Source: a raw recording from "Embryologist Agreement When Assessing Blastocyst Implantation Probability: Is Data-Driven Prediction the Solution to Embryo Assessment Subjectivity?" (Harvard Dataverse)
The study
Embryologists and a computer model graded videos of human IVF embryos for probability of implantation, and three embryologists also gave morphology scores; the study concerns how far such assessments agree. There are no treatment or control groups.

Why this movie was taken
It is one recording of the collection, not chosen for what it shows, and may be uneventful. It films one living human embryo in a round culture microwell of a time-lapse incubator (EmbryoScope-type, inferred). Grey is label-free transmitted light at one focal plane; the large ring is the wall of the well. No stimulus or treatment is recorded; insemination method, culture conditions, this embryo's grade and its outcome are not given. There are 463 frames, about 15 min apart, from 1.0 h to 116.4 h on the instrument's clock (zero inferred to be insemination); frame 100 = 25.7 h, 200 = 50.8 h, 300 = 75.6 h, 400 = 100.7 h. Pixel size is unknown. The 591 source frames were resampled to even steps, so an occasional frame repeats; a later part with no embryo in view was cut. The compressed video was shrunk, corner labels were blanked, and frames were not registered. Abrupt whole-field changes of position, focus or brightness are probably from the instrument or dish handling.

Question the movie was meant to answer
How does this embryo's appearance change over the recording, what events occur and when, and what could an observer use to grade it?

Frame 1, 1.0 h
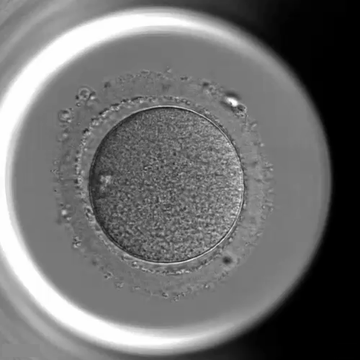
This is one human egg, about an hour after inferred insemination. A single large, evenly granular cell fills most of its coat, with no cleavage furrow and no visible pronuclei. That is expected this early: in human fertilization generally, the sperm triggers calcium waves, the egg finishes meiosis II and extrudes a second polar body, and pronuclei appear several hours later. Fertilization cannot be confirmed here.

The zona pellucida, a glycoprotein shell, probably lies between the two speckled rings. The inner granules would then sit in the perivitelline space, which is wider on one side of the cell. The rounded bodies on the outer edge are probably leftover cumulus or corona cells. I cannot identify a polar body at this focal plane. A pale patch near the cortex, on the side with the wider space, has no clear identity; it may be an organelle cluster or inclusion.

If development proceeds, maternal stores should drive the first cleavages, the embryonic genome should take over mainly around the four- to eight-cell stage, and compaction and blastocyst formation should follow by days 4 to 5. The recording lets an observer grade pronuclei, division timing, symmetry, fragmentation, and later the inner cell mass and trophectoderm.

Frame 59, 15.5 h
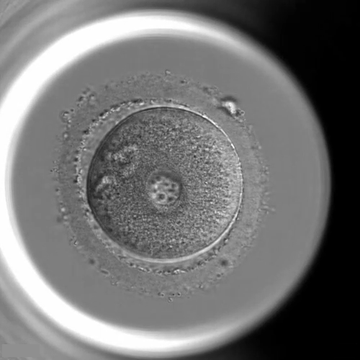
The egg has become activated and entered the pronuclear stage. A smoother central zone clears in the cytoplasm by 5.2 h, a faint nucleus is visible there at 6.2–7.0 h, and it enlarges and sharpens through 13 h, probably as chromatin decondenses inside a new envelope that imports protein. Its several dark bodies become distinct by about 14–15.5 h. They are nucleolar precursor bodies, and their growth probably reflects assembly and fusion. In human zygotes generally, DNA replication occurs during this stage.

Only one pronuclear outline is clear at first. From about 13.7 h a second, smoother circle emerges, offset from the first and partly overlapping it, and both arcs can be followed at 15.5 h. Two pronuclei lying almost one above the other are therefore likely, as expected after normal fertilization, although overlap means a further pronucleus out of focus cannot be excluded.

The pale cortical patch gains a neighbour by 3.2–4.2 h, and both later become irregular. The timing would suit a second polar body joining the first, seen over the egg's edge, but cytoplasmic inclusions are an alternative. There is no cleavage yet.

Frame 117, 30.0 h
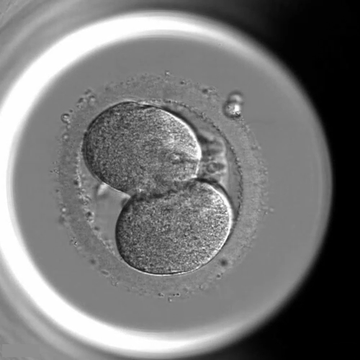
The zygote has completed its first mitosis and is now a two-cell embryo. The two overlapping pronuclear outlines slide further apart from about 17 h and are plain by 20–23 h, which strengthens the case for normal two-pronucleus fertilization. The nucleolar precursor bodies gather toward the overlap, where human zygotes generally cluster chromatin before spindle assembly.

Both pronuclei are still present at 23.7 h and gone by 24.2 h, as expected when CDK1 activity dismantles their envelopes. The cell's outline also becomes less round, probably as its cortex prepares for division. A cleavage furrow indents the cell at 26.5 h, presumably drawn in by an actomyosin ring, and it is in two by 26.7 h, with blebs, fragments and membrane strands around the cleavage plane. At 27.2–28.4 h the upper blastomere carries a large, nearly granule-free lobe beside its rounded granular body; granules refill it by about 29 h, so this lobe was taken back into the cell rather than shed. By 30.0 h the blastomeres are rounder, similar in size and pressed together, with less debris visible, though some may lie out of focus.

One pale patch rounds up by 24.2 h, favouring a polar body. No daughter nuclei are clear. Graders could use the pronuclear fading, division time, symmetry and transient fragmentation.

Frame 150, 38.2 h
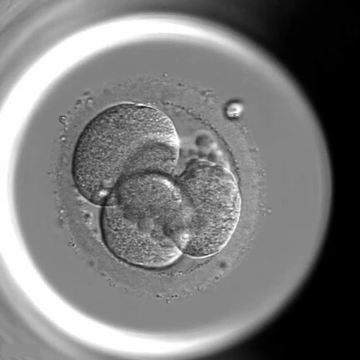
The embryo has completed most or all of its second round of cleavage. After the first division the two blastomeres stay in a quiet interphase, rounding and sliding over each other until 37.7 h. In human embryos generally, DNA is replicated and maternal stores drive the cycle during this gap. Small dark spots near the upper cell's centre at 31.5 h may be nucleoli; its cytoplasm looks more uniform at 37.0 h, perhaps after nuclear envelope breakdown, but this is weak evidence.

The lower blastomere goes first: it is whole at 37.7 h and has become two similar-sized daughters by 38.0 h, while the upper cell is still large and undivided in outline. By 38.2 h the upper cell has become smaller and a curved edge appears within it, so it has probably divided about 15 minutes later, giving four cells, although one is largely hidden by its neighbours. Small rounded bodies near the new cleft are probably blebs or fragments.

Fragments beside the blastomeres persist, so not all the earlier debris was reabsorbed. The pale body lay outside the cells at 30.0 h before a blastomere overlapped it, favouring a polar body or fragment over an inclusion. Graders could note a two-cell stage of about 11 h and near-synchronous second divisions.

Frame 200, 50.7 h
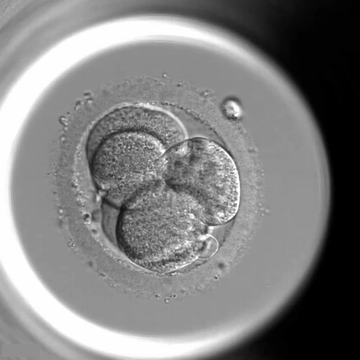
The embryo has spent most of this interval at a probable four-cell stage and now appears to be starting its third round of cleavage. From 40.2 to 48.7 h, a curved cell edge persists between the upper and lower blastomeres, supporting a fourth cell overlapped by its neighbours. The cells shift only slightly, consistent with interphase. In human embryos generally, DNA is copied during this gap and the major wave of embryonic genome activation approaches.

From about 49.2 h the upper blastomere rounds up until it is nearly circular and smooth at 49.7–50.5 h, covering the curved edge, as expected when cortical tension rises for mitosis. Between 50.5 and 50.7 h a smaller, rounded cell overlapping a crescent of another replaces it, so it has probably divided. Five cells are likely, one of them largely hidden; the lower and right-hand blastomeres are still whole.

Most fragments beside the right-hand blastomere leave view by 40.2 h, through reabsorption or movement out of focus. A clear, granule-poor body remains beside the lower cell and is now more exposed, and a clear bleb appears on its opposite side at 50.7 h; they may be blebs, fragments or a polar body. Graders could use the roughly 12-hour four-cell stage.

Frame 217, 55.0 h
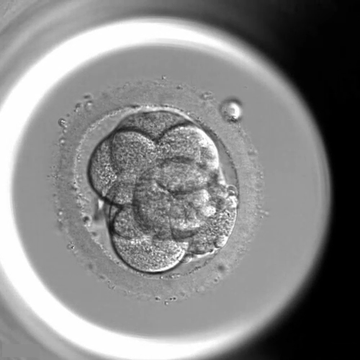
The embryo has largely completed its third round of cleavage, going from about five cells to probably seven to nine, close to the eight-cell stage. This supports the earlier view that division had begun by 50.7 h. The lower blastomere gives way to smaller, overlapping cells at 51.0 h and the large right-hand one at 51.7 h. With the upper cell's division at 50.7 h, three visible divisions fall within about an hour. This near-synchrony suggests similar cell-cycle timing among sister cells, although overlap prevents an exact count and hides the fourth.

From 53.0 to 55.0 h the layout changes more slowly. Cell edges become rounder and clearer, including a central cell or pair, probably as the cortex relaxes after cytokinesis and daughters settle against each other. Adhesion is still loose, with deep clefts and no compaction.

Small bodies appear along the right and lower margins during division and partly persist; they are probably blebs or fragments. The clear body stays beside the lower cell until about 54.5 h and is then no longer distinct, probably hidden. Graders could use the short division window, about 50.5–51.7 h, plus symmetry and fragmentation.

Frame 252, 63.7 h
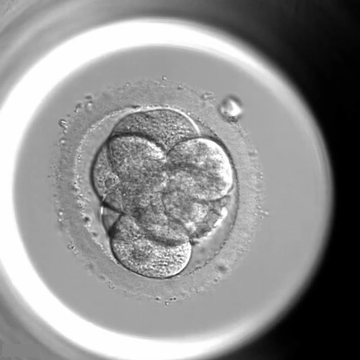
The embryo pauses near the eight-cell stage, with its cells rearranging but none clearly dividing. The upper and left blastomeres keep their positions, consistent with interphase. In human embryos generally, DNA replication and major embryonic genome activation overlap this period, though neither is visible here. A faint round outline in the upper-left cell at 56.5 h and dark spots in the lower cell at 62.2–63.7 h may be nuclei or nucleoli.

The main change is on the lower right. A granular cell there reaches the zona until 58.0 h, then its margin draws inward, widening the perivitelline space. It probably slid beneath its neighbours, although division or fragmentation could also contribute. Small bodies pack along this margin by 60.7–62.2 h; a vacuole-like body appears only at 58.0–59.4 h.

A clear wedge between the left and lower cells from 59.4 h may be the lost clear body. Inner boundaries are blurred, but deep outer clefts argue against compaction. Graders could note the pause and localized fragmentation.

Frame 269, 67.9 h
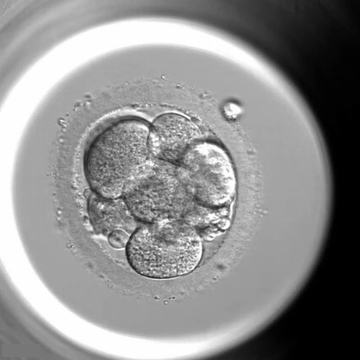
The embryo remains loosely adherent and uncompacted, and its blastomeres rearrange slowly until 67.2 h, then abruptly. Between 67.2 and 67.7 h, the broad upper cell seen behind its neighbours gives way to a smaller, sharp cell at the top and a blurred crescent farther left, so it has probably divided and ended the eight-cell pause, although I cannot follow a furrow. At the same time the upper-left cell becomes large, round and evenly granular. The right and lower cells barely move, so local events are likelier than whole-embryo rotation.

The exposed upper-left cell is larger than the top cell but about as wide as the lower one, so it is better read as an undivided blastomere rounding up, perhaps for mitosis, than as an unusually large or lagging cell. The lower cell separates more cleanly, and the dark spot in it changes position and blurs by 65.9 h. Nuclear envelope breakdown is possible, but the cell has not divided, so focus or movement could explain this.

The clear wedge at lower left gives way to a granular cell or large fragment by 67.2 h, with a round, clear body beside it. The lower-right bodies become distinct vesicles, strengthening the case for persistent fragmentation. Graders could note resumed division and fragments.

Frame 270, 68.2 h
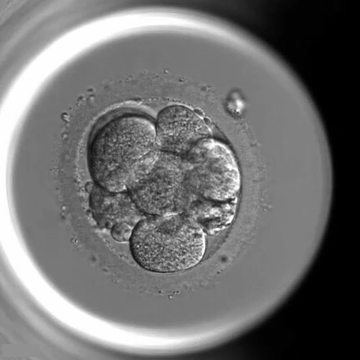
The embryo shows no clear developmental step in this quarter hour. The same large blastomeres keep their neighbours and deep clefts, with no new furrow, daughter cell or compaction. The abrupt rearrangement before 67.9 h has therefore not continued, and the unequal cell sizes persist.

The upper-left blastomere appears slightly farther from the zona, with a wider dark crescent between them. It may have rounded slightly, or the crescent may be the edge of a deeper cell. The whole field also shifts and changes brightness and probably focus, so I would not read this as true shrinkage.

Two small bodies between the top blastomere and the zona are now more distinct, and the round body at the lower left looks smaller and more granular. These are probably existing fragments or blebs seen in a different plane, rather than newly shed ones. They reinforce the evidence for fragmentation but do not show it getting worse.

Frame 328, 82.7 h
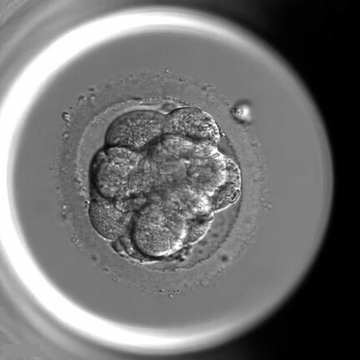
The embryo has resumed cleavage and is probably beginning to compact. The rounded upper-left blastomere elongates at 69.0 h and is two cells by 69.2 h; the lower one is replaced by a smaller round cell over a crescent-shaped neighbour at 70.2–70.7 h. The embryo now has perhaps 10–16 cells, though overlap prevents a count. Neither cell was clearly lagging: euploid human embryos reach nine cells at a median of about 70 h, with a normal range of roughly 62–78 h (PMC11540439).

From about 75.4 h, boundaries blur among the central and right-hand cells, while the two left-hand cells stay round and distinct through 80.2 h. By 82.7 h the upper-left cell has drawn into the group, and perivitelline space has opened at the upper left and lower right. In human embryos generally, cortical actomyosin tension drives compaction, with E-cadherin holding cells together. Overlap and new divisions could also blur these borders, and deep outer clefts show that compaction is incomplete.

Small bodies persist along the lower margin, probably excluded fragments. Graders could note uneven, partial compaction.

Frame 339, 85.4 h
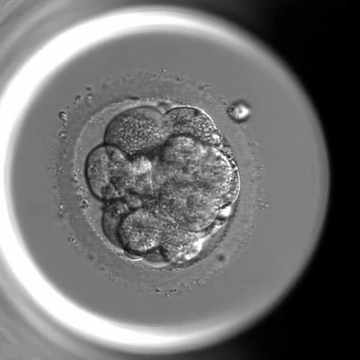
The embryo is still dividing while it compacts, so different cells are at different stages. The lower blastomere rounds and broadens through 83.9 h, shows a notch at its margin by 84.4 h, and becomes two adjacent daughters by 84.9 h. This is probably mitotic rounding, when cortical tension rises, followed by actomyosin furrowing. The daughters fill much of the perivitelline space that had opened at the lower right.

The left-hand cell broadens by 84.4 h, then gives way to several small rounded bodies by 84.9 h. It has probably divided with blebbing, but uneven cleavage or fragmentation could look the same. By 85.4 h a smoother outline encloses or overlaps some of these bodies.

The central and right-hand cells form a broader, smoother mass with blurred borders, supporting local compaction. The two upper cells keep their rounded outlines, though the border between them softens. Deep clefts around the upper and left cells show that the drawing-in suggested at 82.7 h was limited. Graders could note asynchronous division and partial compaction.

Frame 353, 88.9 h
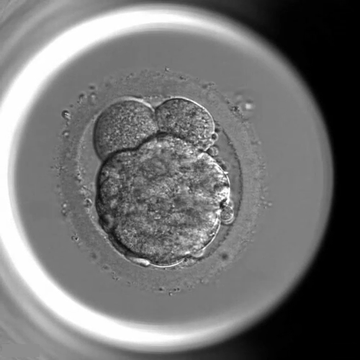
The embryo has compacted into a morula, but only partly, because two blastomeres have been left out. The lower daughters blend into the central mass by 86.7 h. The left-hand cell follows, its border flattening from 86.7 to 87.7 h, and by 88.4–88.9 h one nearly smooth outline encloses these cells. Cortical actomyosin tension and spreading E-cadherin contacts probably drive this, hiding cell borders without fusing the cells.

The two upper cells instead become rounder, with a sharp cleft between them and against the mass. The softening of their shared border at 85.4 h was therefore not early compaction. Weak adhesion or mismatched contractility could exclude them; in other human embryos, excluded cells are often chromosomally abnormal, which cannot be judged here.

As the mass rounds up, perivitelline space opens on the right and exposes small fragments at its margin. The bodies around the left cell are no longer distinct, perhaps reabsorbed, enclosed or hidden. Graders could note compaction at about 86–89 h and the substantial volume excluded.

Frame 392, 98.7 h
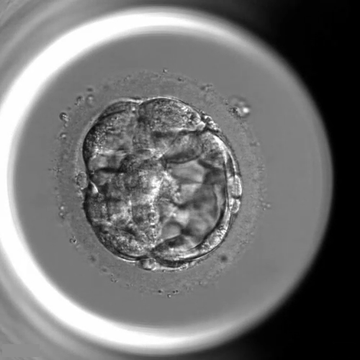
The embryo has become an early blastocyst, pumping fluid into a new cavity. Small clear pockets are possible on the right by 95.4 h, are definite by 96.4–96.9 h, and by 98.7 h have merged or enlarged into a broad cavity bounded by a thin, curved cell layer, the probable trophectoderm. In mammalian embryos generally, tight junctions seal this epithelium while Na⁺/K⁺-ATPase moves sodium inward and water follows. The embryo swells until the perivitelline space nearly closes, trapping fragments against the zona.

The upper-left excluded cell divides first: at 89.2 h two outlines replace it, and its daughters then overlap and by 93.9 h are hidden by or joined to the mass. The upper-right cell looks smaller after 89.9 h, when rounded bodies appear beneath it, perhaps after dividing too. It can then be followed as it flattens from 92.2 h into a cap and, by 96.9 h, a lens over the cavity. Exclusion at 88.9 h was therefore at least partly temporary, although a rounded granular cell at upper left at 96.9 h leaves full integration there unproven.

Denser cells on the left might include the inner cell mass, but none is distinct. Graders could note cavitation at about 95–97 h, within the range of euploid embryos (PMC11540439).

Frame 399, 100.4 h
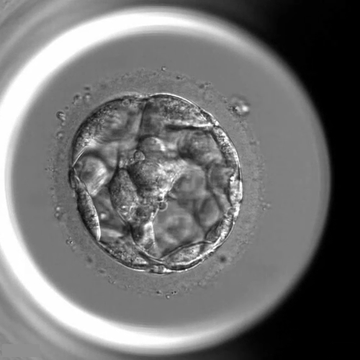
The blastocyst is expanding quickly, and its cavity now reaches most of the embryo. Clear spaces open on the left from about 99.2–99.4 h, and by 100.4 h they separate the central cells from the left wall. Continued ion pumping and water entry probably drive this, although several pockets may still be separated by cells or strands. The embryo enlarges mainly leftward, filling the old notch and pressing against the zona, whose outer edge barely moves.

Outer cells on the left and lower margins stretch into thin, lens-shaped trophectoderm. The two upper cells also form arcs along the wall, strengthening the case that the earlier excluded cells have joined it, though their identity is not certain.

The central granular mass tightens and stays tethered to the lower wall. It is a candidate inner cell mass, replacing the vague left-sided one, but could be wall cells seen face-on. Small vesicles beside it are probably fragments or blebs. Graders could note rapid expansion and a few large trophectoderm cells.

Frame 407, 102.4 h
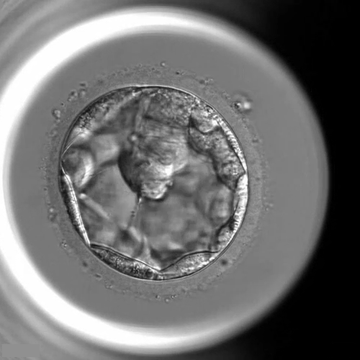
The blastocyst keeps expanding as its pockets merge into one dominant cavity, and the candidate inner cell mass pulls free of the lower wall. Its stalk there narrows through 101.7 h, and by 102.4 h only a beaded thread remains. The mass rounds up by 102.2 h, then retracts toward the upper wall. Cavity pressure and trophectoderm stretching probably strain the contact while cell-cell adhesion and cortical tension gather the mass, although a focal shift could exaggerate its rise. The lower tether noted at 100.4 h was therefore transient; its main anchorage is probably above, strengthening the inner cell mass interpretation.

The embryo's diameter grows by roughly a tenth, its outline becomes nearly circular, and the zona's outer edge now moves outward slightly, so the shell is both thinning and stretching. The wall cells meet at pointed junctions, consistent with a taut epithelium. A rounded upper-right cell gives way to a longer, lobed profile by 102.4 h, through spreading, division or overlap. Graders could note full cavitation and a cohesive inner mass.

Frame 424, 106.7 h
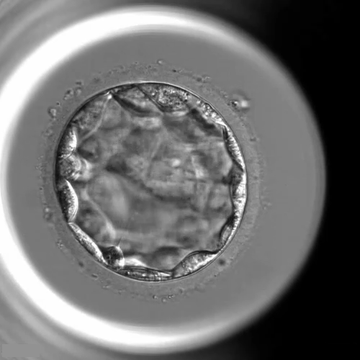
The blastocyst keeps a nearly full cavity but pulses rather than expanding steadily. Its diameter drops by about 6% between 102.7 and 102.9 h, recovers by 104.2 h, then drops by about 7% at 104.7 h, when the outline turns lumpy, wall cells thicken and perivitelline space reopens at the upper left. Each dip is close to a fifth of the volume if near-spherical, and refilling takes over an hour, so loss is much faster than pumping. By 106.2–106.4 h it has regained its earlier size and presses on the zona. Brief leakage through tight junctions, perhaps during cell division, or trophectoderm contraction could explain this, with ion pumping refilling the cavity.

More, shorter profiles now line the wall, especially at lower left and top, so the trophectoderm has probably gained cells, although rearrangement contributes. At the foot of the tether, a lower-left wall cell rounds up at 104.4–104.7 h; a small spike on the rounded, dark cell there at 106.7 h is probably the tether's remnant.

The candidate inner cell mass broadens from 103.9 h and is a blurred, flattened patch by 106.7 h, probably spreading along a wall out of focus. Its upper anchorage, proposed at 102.4 h, is therefore less certain. The tether thins after 104.4 h and is lost by 106.2 h. Graders could credit the cohesive-looking trophectoderm, but the inner cell mass is hard to score here.

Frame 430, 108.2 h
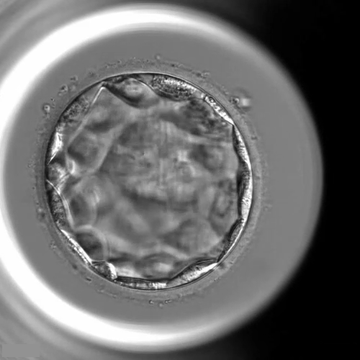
The blastocyst has moved from pulsing to steady expansion. Its diameter rises in small steps with no dip, by about 8% over 1.5 h, which is roughly a quarter more volume if it is near-spherical. Net ion pumping and water entry probably now outpace leakage through the tight junctions. The zona's outer edge moves out less than the embryo, so the shell is both stretching and thinning, but it remains unbroken and there is no hatching.

The trophectoderm takes up the strain. The left wall cells flatten from lenses into thinner sheets, and the cell edge spanning the upper left becomes straighter and sharper, as expected under tension. The rounded dark cell at lower left loses its spike by 106.9 h and then flattens along the wall. It stays in the epithelium, so extrusion is unlikely; losing the last of the tether and being stretched by the swelling cavity would both flatten it.

The candidate inner cell mass remains a broad, blurred central patch, probably above or below focus, and could include wall cells seen face-on. Graders could credit expansion but still not score it reliably.

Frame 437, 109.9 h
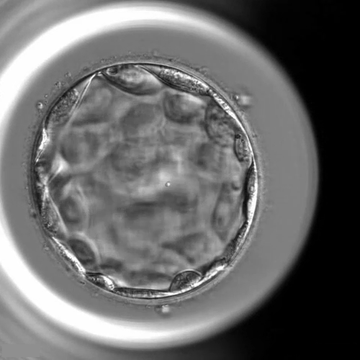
The blastocyst keeps expanding while its trophectoderm divides. Its diameter rises without a dip by about 8%, or roughly a quarter in volume if near-spherical, so fluid entry still outpaces leakage. The zona is visibly thinner.

The first sign of a possible breach comes at 109.9 h, when a small, refractile body appears just outside the zona at the lower pole, where only a speck lay at 109.7 h. It could be the tip of a trophectoderm process squeezed through a small opening, or an extruded vesicle. No gap or neck is visible, so hatching cannot be called.

At the upper right, a wall cell bulges into the cavity as a large oval by 109.4 h, and two rounded cells occupy its place by 109.7 h. This is probably mitotic rounding and cytokinesis, although an overlapping neighbour coming into view could look similar. By 109.9 h the pair has begun to flatten and spread. A lower wall cell changes from a lens to a dome between 109.7 and 109.9 h and may be entering mitosis. Because swelling continues through this probable division, its junctions seem to hold, which weakens division alone as the cause of the earlier dips.

The candidate inner cell mass stays blurred among out-of-focus wall cells. Graders could credit full expansion and a growing trophectoderm.

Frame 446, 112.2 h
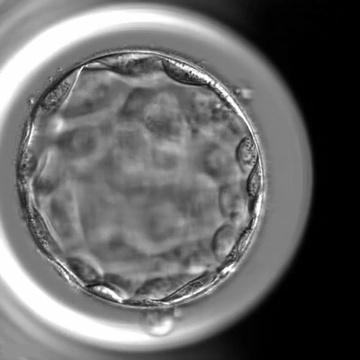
The blastocyst may be starting to hatch. The small body outside the zona at the lower pole persists from 109.9 h; a second, clear lobe forms beside it at 111.2 h, swells abruptly into a rounded bleb by 111.4–111.7 h, and is still large at 112.2 h. A trophectoderm process has probably herniated through a small opening, pushed by cavity pressure and perhaps helped by zona proteases. No gap or connecting neck is visible, so extruded vesicles or swelling of debris remain possible.

The embryo widens by about 10%, or roughly a third in volume if near-spherical, without collapsing, so ion-driven fluid entry still outpaces any leakage. Along the right wall, one elongated cell gives way to two rounded cells by 110.4 h, which then move apart; this is probably trophectoderm division, although overlap could mimic it. The earlier upper-right pair flattens and blurs. The lower dome flattens by 110.7 h without a visible furrow, weakening the suggestion that it was entering mitosis.

The candidate inner cell mass is still unscorable. Graders could note strong expansion and possible hatching.

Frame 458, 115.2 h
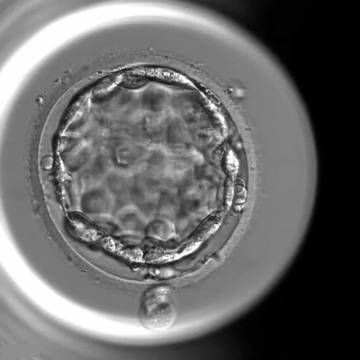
The blastocyst has collapsed and started to refill. Its size plateaus until 114.2 h and slips only slightly by 114.4 h; one frame later, at 114.7 h, its diameter is about a third below the plateau, a loss of roughly two-thirds of its volume if near-spherical. Loss within about 15 minutes implies that fluid escaped through opened junctions or a torn wall, probably with trophectoderm contraction. Refilling begins at once: by 114.9–115.2 h the embryo is rounder and about 15% wider than at its smallest, so the epithelium has probably resealed enough for ion pumping to work, though relaxation of contracted cells could help.

The zona recoils, its inner face narrowing by about a tenth at 114.7 h and further by 114.9 h, and it visibly thickens, showing that much of its stretch was elastic. Released from tension, the wall cells shorten and thicken, and fragments lie in the reopened perivitelline space.

At 114.7 h the wall tapers into a strand pointing toward the outside bleb, and a small dark plug stays on the zona's inner face next to it. Both strengthen the herniation interpretation and make a leak there plausible. The small lobe beside the bleb swells from 113.4 h. The bleb stays outside during collapse and looks elongated and granular by 115.2 h, perhaps holding trapped cell material. No inner cell mass is distinct. Graders could note collapse, partial recovery and possible early hatching.

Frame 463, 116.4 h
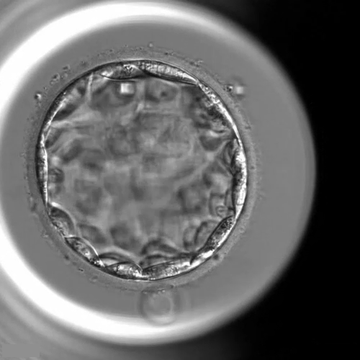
The blastocyst is re-expanding, so its trophectoderm is again tight enough for ion pumping and water entry to outpace leakage. Its diameter rises by about 12% in 1.2 h, roughly 40% in volume if near-spherical, and the outline becomes nearly circular. The perivitelline space closes almost completely by 115.9 h; swelling then continues against the zona, although the embryo remains smaller than before collapse. The wall cells stretch back into thinner, overlapping lenses, and the fragments beside them disappear from view, probably squeezed flat or moved out of focus.

The elongated outside bleb was probably two overlapping bodies: they separate at 115.4–115.7 h, then look like one clear sphere by 115.9 h, through overlap, merging or refilling. Their rearrangement without a visible neck makes early hatching less certain; extruded vesicles are possible.

No compact inner cell mass is distinct. Graders could credit recovery from collapse and a many-celled, continuous-looking trophectoderm, but neither inner-mass quality nor implantation can be judged from this focal plane.

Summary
A human zygote cleaves without growing, then becomes an epithelium that pumps fluid inward. Two probable pronuclei, overlapping from about 13.7 h, vanished between 23.7 and 24.2 h. The embryo had two cells by 26.7 h, probably four by 38.2 h, and about seven to nine by 55.0 h after divisions at 50.5–51.7 h. After a pause, cleavage resumed asynchronously from about 67.5–70.7 h. Partial compaction by 86–89 h, presumably through actomyosin tension and E-cadherin adhesion, left two cells outside; one divided at 89.2 h.

Clear pockets appeared at 95.4–96.9 h and merged into one dominant cavity by 102.4 h. In mammalian embryos generally, Na⁺/K⁺-ATPase drives water in and tight junctions retain it. The trophectoderm stretched and probably divided, while the zona thinned. Brief dips of 6–7% in diameter at 102.9 and 104.7 h preceded sustained expansion. A small body appeared outside the zona at 109.9 h and swelled at 111.2–111.7 h, and the blastocyst collapsed between 114.4 and 114.7 h. It was refilling through 116.4 h, with the zona again thinned against it.

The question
The movie answers this partly. The main stages and their timing are clear: pronuclear fading (24 h), two cells (26.7 h), cavitation (95.4–98.7 h), expansion (100.4–112.2 h), and collapse and refilling (114.7–116.4 h). Probable four- and eight-cell stages (38.2–50.5 and about 52–67 h) and partial compaction (88.9 h) are less exact because cells overlap.

Favourable features for a grader are orderly early divisions, timings for resumed cleavage, morula and cavitation that fall within ranges reported for euploid embryos (PMC11540439), strong expansion, and a many-celled, continuous-looking trophectoderm (106.7, 116.4 h). Less favourable are persistent fragments, incomplete compaction and the late collapse; in pooled studies spontaneous collapse goes with fewer euploid embryos and ongoing pregnancies, but live birth did not differ clearly (PMC10546075). The inner cell mass cannot be scored reliably, and hatching is uncertain. Implantation and agreement between graders cannot be judged here.

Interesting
1. Two cells excluded at 88.9 h later seemed to join the blastocyst wall (92.2–100.4 h). Excluded cells in some other human blastocysts stayed outside and had lost chromosomes (PMC5575028), so here delayed adhesion or polarization is an alternative to permanent rejection. Exclusion is clear; the upper-right cell, or a daughter of it, can be followed into the wall, while the fate of the upper-left daughters is uncertain. Membrane-labelled three-dimensional lineage tracing in donated research embryos, followed by single-cell chromosome analysis, would test it.

2. Collapse removed roughly two-thirds of the estimated volume within about 15 minutes, and the thinned zona recoiled. This suggests stored elastic tension and reversible epithelial leakage. Collapse and recoil are clear; the leak's site is unknown. Fluorescent dextran, tight-junction imaging and cavity-pressure measurements could locate it, and contractility inhibitors could test whether contraction triggers it.

3. A clear body appeared outside the zona nearly five hours before collapse, and a wall strand and a plug on the zona's inner face later lay in line with it. It could be a herniated trophectoderm bleb or an extruded vesicle. Another embryo of the collection (LIDI_1272) also shows bodies outside the zona during expansion, so this is not unique. Its presence is clear, but its connection is unproven. Membrane and DNA dyes with three-dimensional imaging would reveal any neck, zona opening or nucleus.

